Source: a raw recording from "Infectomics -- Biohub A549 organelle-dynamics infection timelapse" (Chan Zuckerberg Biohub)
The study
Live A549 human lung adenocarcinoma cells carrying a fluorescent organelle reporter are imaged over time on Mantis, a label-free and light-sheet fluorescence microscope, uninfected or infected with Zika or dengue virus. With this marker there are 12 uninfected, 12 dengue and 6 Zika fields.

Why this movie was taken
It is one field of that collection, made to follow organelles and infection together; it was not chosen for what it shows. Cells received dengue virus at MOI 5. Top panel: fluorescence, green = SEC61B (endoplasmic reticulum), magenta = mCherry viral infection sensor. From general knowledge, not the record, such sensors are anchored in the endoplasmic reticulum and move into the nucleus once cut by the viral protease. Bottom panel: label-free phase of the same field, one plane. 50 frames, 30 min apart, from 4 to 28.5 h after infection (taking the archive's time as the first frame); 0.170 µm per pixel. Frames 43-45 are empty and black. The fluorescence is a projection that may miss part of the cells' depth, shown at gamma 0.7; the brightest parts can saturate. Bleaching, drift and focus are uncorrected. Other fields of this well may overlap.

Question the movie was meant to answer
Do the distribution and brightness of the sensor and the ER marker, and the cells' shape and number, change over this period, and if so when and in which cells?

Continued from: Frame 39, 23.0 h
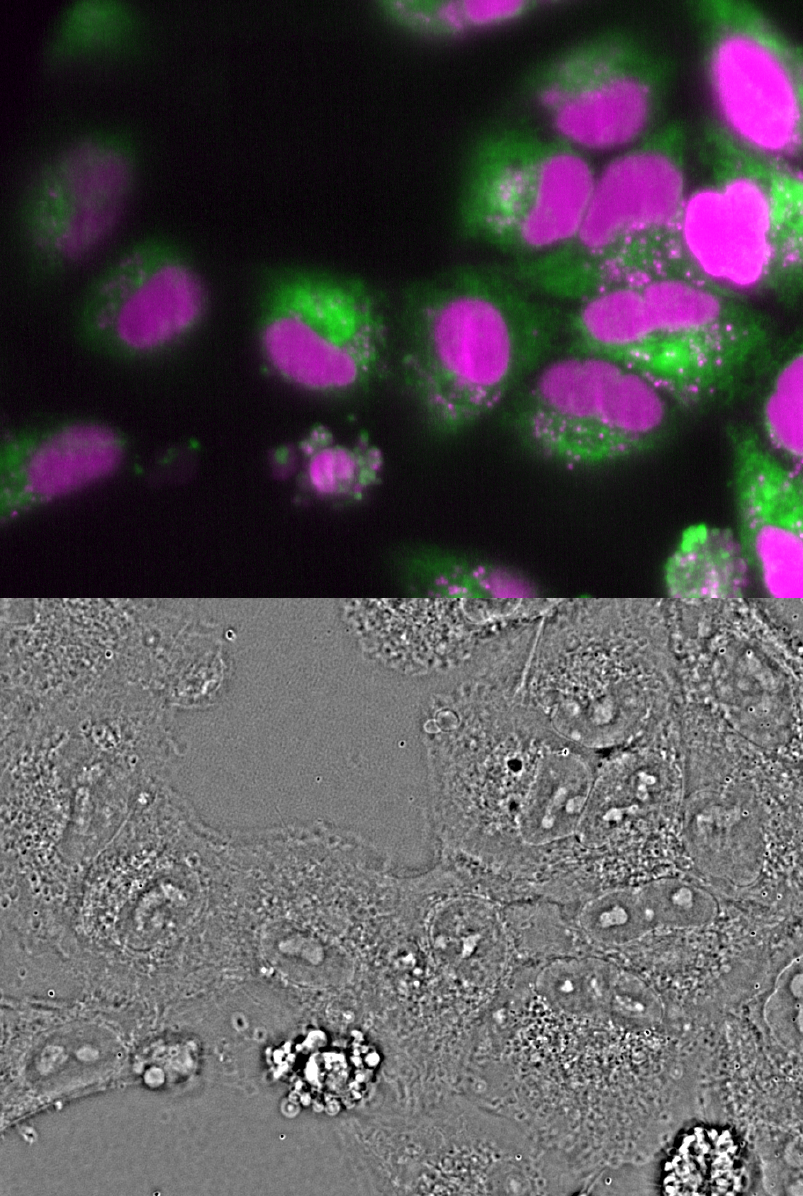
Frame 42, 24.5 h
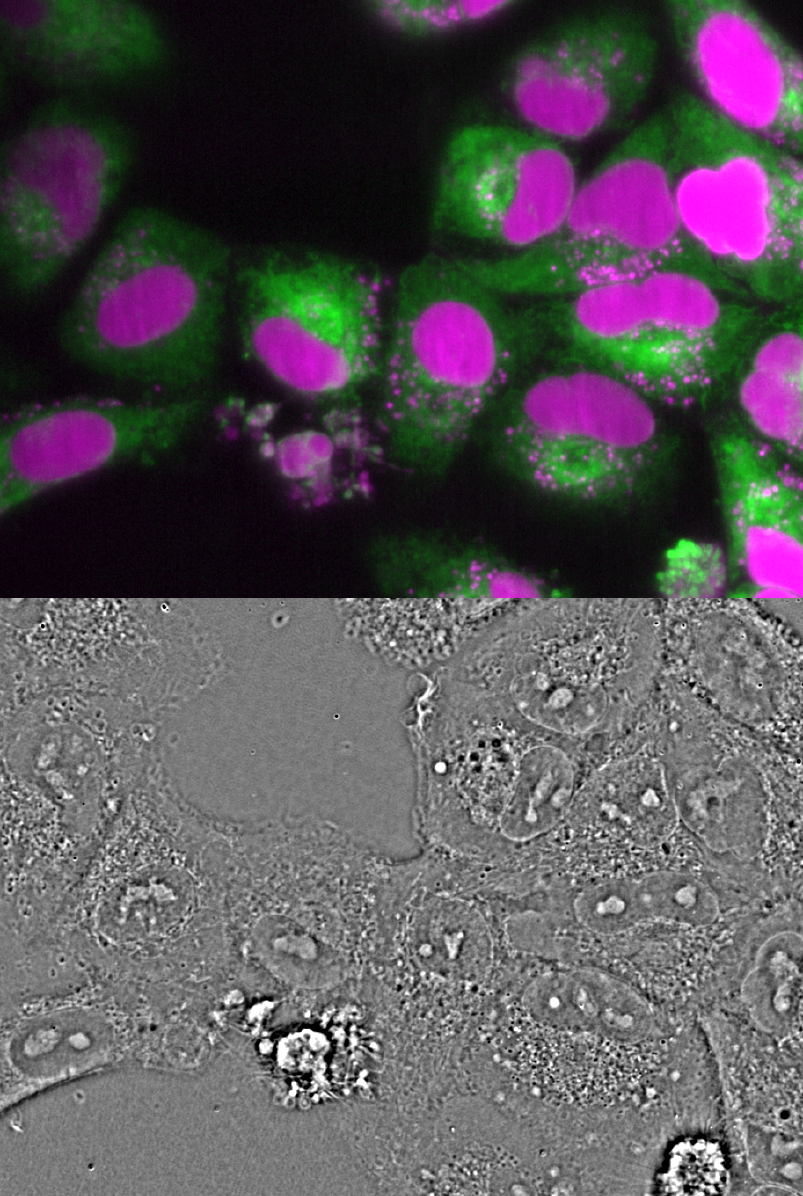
The main corpse, the right daughter of the bridging cell, is disintegrating rather than condensing. Its blebs loosen at 23.5 h and by 24.5 h sprawl as debris with scattered mCherry puncta, while the rounded mCherry core becomes paler and subdivided. This fits late apoptosis passing into secondary necrosis. Its surviving sister spreads toward it: the small apoptotic cluster beside the sister flattens to a ghost by 23.5 h, and SEC61B-bearing cytoplasm reaches that area by 24.5 h. Rupture or detachment could explain the loss as well as engulfment. The older corpse stays compact.

In an upper-left island cell facing the gap, dark droplets multiply in phase, mostly from 24.0 h, around a juxtanuclear region where SEC61B resolves as a ring enclosing sensor puncta. Lipid droplets or vacuoles around a Golgi-centrosome zone are plausible. A viral ER compartment is a real alternative: similar rings occur in another dengue field and were not obvious in uninfected ones, and dengue is known to replicate in perinuclear ER concentrations (PMC10754076). Its free edge straightens and ruffles by 24.5 h.

Nuclear mCherry rises together with sharper peripheral ER from 24.0 h, so focus probably explains it, and the granule-rich nucleus's crease softens. No new activation is clear.

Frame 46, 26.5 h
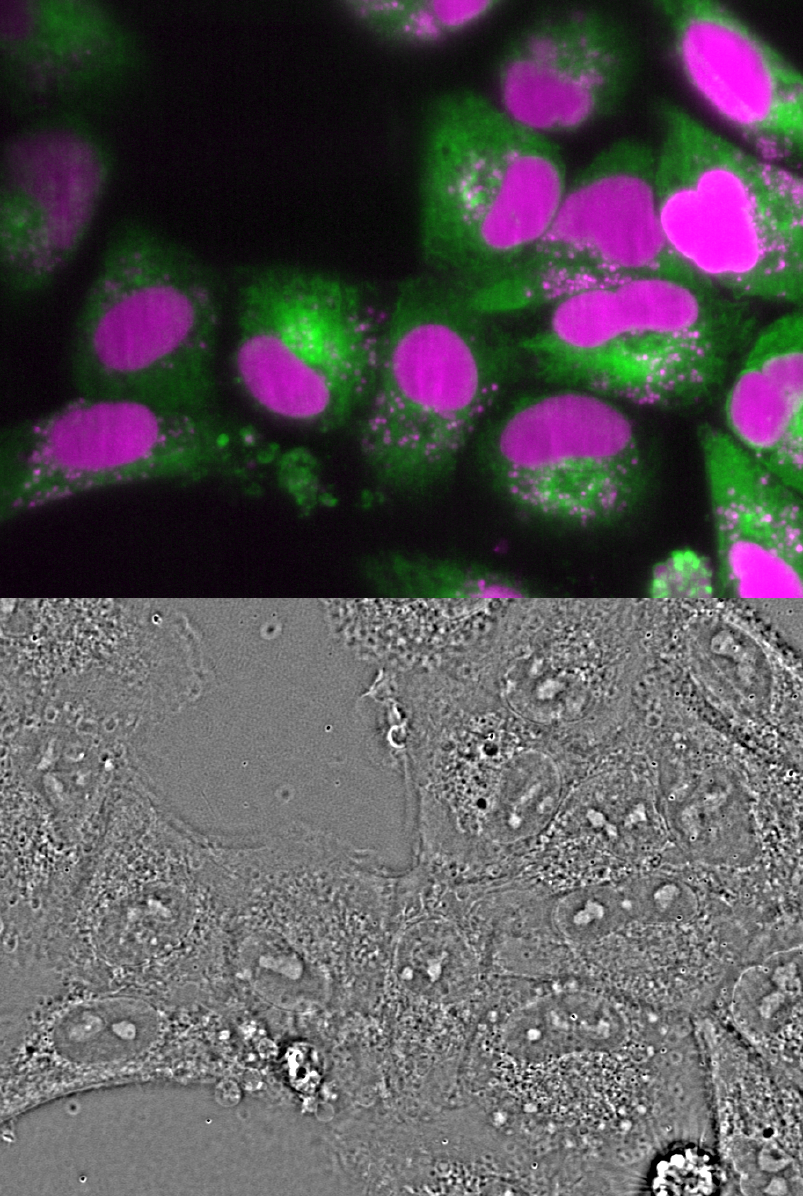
The surviving bridging-cell sister reverses again and moves back toward its dead sister. Relative to its neighbours, its nucleus advances about 10 µm, while its lower edge stays taut and concave. Lost resistance ahead and actin-driven protrusion could explain this, but no images exist between 25 and 26 h, so its speed is unknown.

The corpse it approaches has shrunk to a small refractile remnant and scattered SEC61B-bearing vesicles, some at the sister's leading margin; one larger SEC61B body within the remnant looks ring-like. Its rounded mCherry core is gone, probably through rupture, detachment or digestion. Engulfment by the sister is plausible but was not seen. The older corpse remains compact, so the two are clearing at different rates.

In the upper-left island cell, dark droplets persist, perhaps somewhat fewer, and its SEC61B ring loosens. Loosening does not decide between a Golgi-centrosome zone and a viral compartment, because the latter also grow, move and merge in other work (PMC10754076).

The brightest island nucleus smooths into fewer lobes, and the granule-rich nucleus loses its crease. mCherry stays nuclear in the same cells, with no clear new activation.

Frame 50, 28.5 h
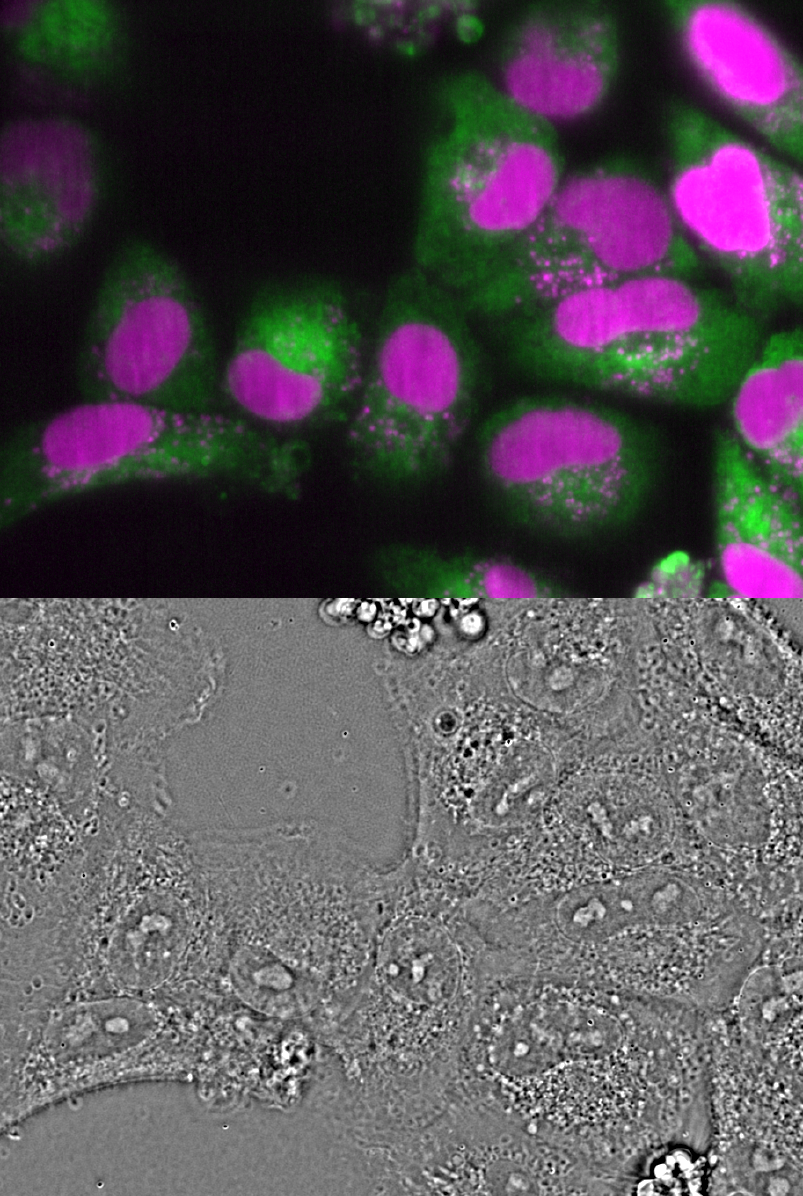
A third cell now dies, at the upper margin between the gap and the island. It is still spread and granular with an mCherry-filled nucleus at 26.5 h; refractile bodies enter view at 28.0 h, and by 28.5 h it is a cluster of blebs with separate SEC61B-bearing vesicles and scattered puncta. The fast collapse fits apoptosis. Infection probably raises the risk, since corpses accumulate in other dengue fields, including one without the sensor, but not in the uninfected ones. What singles out this cell is unknown, because most equally filled neighbours survive.

The surviving bridging-cell sister stops migrating its nucleus yet extends SEC61B-bearing cytoplasm and sensor puncta along its taut edge to the corpse remnant. The remnant shrinks and loses part of its refractility, and the ring-like SEC61B body inside it, present since 26.5 h, dims at the sister's tip. Gradual engulfment is possible, though overlap with disintegrating debris would look similar. The older corpse stays refractile; a SEC61B-rich bleb protrudes from it at 27.5 h and draws back by 28.5 h.

mCherry remains in the same nuclei, with no clear new activation. Blurred puncta and ER suggest that fading peripheral SEC61B is again focal.

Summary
A549 cells carry an ER marker, SEC61B, and a sensor probably freed from the ER by the dengue protease, letting mCherry enter the nucleus. At 4 h nuclei are dark, and mCherry sits along the ER and in perinuclear puncta, probably lysosomes. Several nuclei fill from about 5 to 7 h. The central granule-rich cell and its two upper neighbours stay dark until about 10 h, rise without dividing to reach half their plateau near 14 h, and level off after about 18 h. As nuclei fill, the ER loses roughly half or more of its diffuse mCherry relative to SEC61B. Uninfected fields show neither change. Meanwhile the cells close part of the gap by migration and divide. The bridging cell shows the mitotic effect best: mCherry disperses around a dark band at 13 h, and both daughters refill by 14 h, probably by reimporting already-cleaved mCherry. Three cells collapse into blebs, at 19.5, 22.0 and 28.5 h, probably by apoptosis, while equally filled neighbours survive.

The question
Largely answered for the sensor, partly for the rest. The sensor redistributes from ER and puncta to nuclei between about 5 and 18 h, first in gap and island-edge cells and later in the central ones. Nuclei in three uninfected fields (one well) stay dark to 28.5 h, while a second dengue field of this well fills too, so filling depends on infection; puncta fade in both conditions and are not informative. SEC61B over cell-covered area dims by about a third, and little in uninfected fields. It is also more concentrated beside some nuclei, in one gap cell through most of the movie. Its brief losses (16.5 to 17 and 21.5 to 22.5 h) are focal, and the dimming could include focus or cell spreading. Cell shape changes through spreading, migration, mitosis (mainly 10 to 15 h) and death. Corpses accumulate in other dengue fields but not in uninfected ones. Cells crossing the field edges prevent a net count.

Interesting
1. Neighbours at the same MOI reach half their nuclear plateau hours apart, from about 8 h in a gap cell to 14 h in the central cells, and then stop rising as the ER-bound sensor runs low. Exhausted sensor could set the plateau, so it may not report peak protease. Timing is well supported, the reason is not. A sensor with ongoing inducible synthesis, a cleavage-dead version and per-cell viral RNA would test it.

2. Two of the three deaths struck cells with abnormal nuclei: a binucleate cell with a probable micronucleus, and a daughter with a lobed nucleus. Infection probably raises death overall, since a dengue field without the sensor also shows corpses, but nuclear defects may decide who dies first. Confidence is low with so few cells, and other lobed nuclei survived. A chromatin marker with caspase and viral RNA readouts across many infected and uninfected fields would test it.

3. The surviving bridging-cell daughter moves back toward its dead sister by 26.5 h, and its SEC61B-bearing cytoplasm reaches a shrinking remnant with a ring-like SEC61B body by 28.5 h. Epithelial engulfment, perhaps spreading viral material, is possible. I am moderately confident of the approach, weakly of uptake, because the remnant is still partly refractile. Volumetric imaging with a membrane label and pH-sensitive corpse dye, with and without phosphatidylserine blocking, would decide.

